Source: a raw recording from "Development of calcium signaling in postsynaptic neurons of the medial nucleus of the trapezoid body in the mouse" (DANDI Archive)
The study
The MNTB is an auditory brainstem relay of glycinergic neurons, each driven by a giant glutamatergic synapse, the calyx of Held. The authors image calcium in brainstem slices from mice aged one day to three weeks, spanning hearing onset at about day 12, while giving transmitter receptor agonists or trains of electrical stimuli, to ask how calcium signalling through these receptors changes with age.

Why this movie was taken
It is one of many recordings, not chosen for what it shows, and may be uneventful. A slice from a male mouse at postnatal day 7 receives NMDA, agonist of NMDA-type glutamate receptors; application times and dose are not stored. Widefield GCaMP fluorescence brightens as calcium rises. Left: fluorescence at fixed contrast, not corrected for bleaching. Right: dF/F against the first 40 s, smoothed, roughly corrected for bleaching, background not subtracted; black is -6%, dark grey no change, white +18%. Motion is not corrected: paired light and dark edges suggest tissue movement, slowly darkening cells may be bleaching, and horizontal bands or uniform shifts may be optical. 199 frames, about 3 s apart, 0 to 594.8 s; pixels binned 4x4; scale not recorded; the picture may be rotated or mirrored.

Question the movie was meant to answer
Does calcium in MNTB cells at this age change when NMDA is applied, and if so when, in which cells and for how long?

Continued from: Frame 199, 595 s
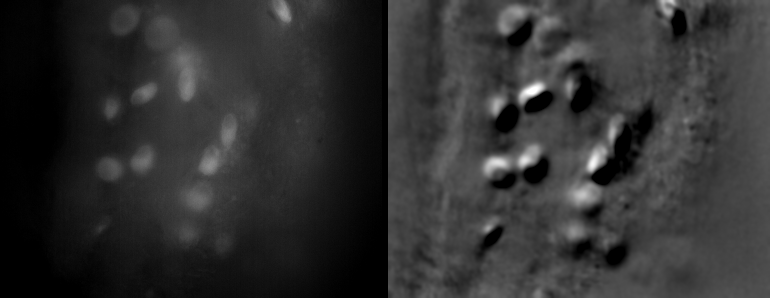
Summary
At P7, MNTB neurons receive glutamate from the calyx of Held. NMDA receptors admit calcium directly and can depolarize the cell, opening voltage-gated channels, while pumps, exchangers and mitochondria limit the rise. The neurons were at baseline at 0 s. One blurred soma beside the upper bright cell rose alone from about 40 s and peaked near 105 s. The round neuron of the lower-left pair rose from about 126-130 s and peaked near 171 s at about double its signal above surrounding tissue. At about 155-162 s its partner, the small elongated cell and a faint soma beside the central bright pair turned upward nearly together, as diffuse tissue light began to rise. Two upper blurred neurons and one below the central pair followed from about 175-190 s and peaked near 245 s, and a deeper neighbour rose from about 200 s and peaked near 285 s. Calcium then fell over minutes, with no new rise through 595 s. The slice crept throughout, by almost half a soma's width, and never stopped, so late remnants are unreliable as calcium.

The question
Yes, probably. Calcium rose in eight of about sixteen neurons between about 126 and 285 s, apart from the one early cell. The larger rises reached about 85-125% of the cell's resting signal above surrounding tissue and halved about 60-70 s after their peaks; the partner and the soma beside the central pair reached about 25-30%, the elongated cell nearly 60%. The other neurons showed no separable rise, at most about a tenth. The near-simultaneous turn of several cells and the tissue at about 160 s suggests NMDA arrival; in four other recordings of this study, two with NMDA and one with AMPA at this age and one with NMDA at P14, the tissue begins to brighten at about 155-170 s. Without application times this is inference, latency cannot be measured, and the two early cells may have been active by themselves.

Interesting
1. Two cells led the shared onset, one by two minutes, and the last peaked almost two minutes after the round one. In vivo, bursts before hearing drive NMDA-receptor-dependent depolarizations here (PMC7689866), but a minute-long climb is slower than a burst. Agonist access, receptor number or depolarization may differ between cells. I am fairly confident of the order, not the cause. Timed, local NMDA puffs with a co-perfused dye, then tetrodotoxin or an NMDA-receptor blocker, would separate these.

2. The strongest responders were dimmer and blurred or rounded, whereas the sharp, bright somata stayed flat apart from fading. In neonatal cortical slices, GCaMP-filled neurons are commonest near the surface and do not join evoked activity, in line with injury and calcium overload (PMC11232372). The same could apply here, or these cells may overexpress GCaMP or differ in type. Confidence is moderate for the difference, low for its cause. A vital dye for dead cells, motion-corrected volumetric imaging and a closing high-potassium challenge would test this.

3. Adjacent deep neurons diverged: the late recruit nearly doubled its signal while its neighbour changed by at most about a tenth. This could reflect different receptor expression, calcium buffering or calyx maturity. Confidence is moderate for the difference, low for its origin. Repeating the application, then patching both cells to measure NMDA currents and calcium clearance, would test it.

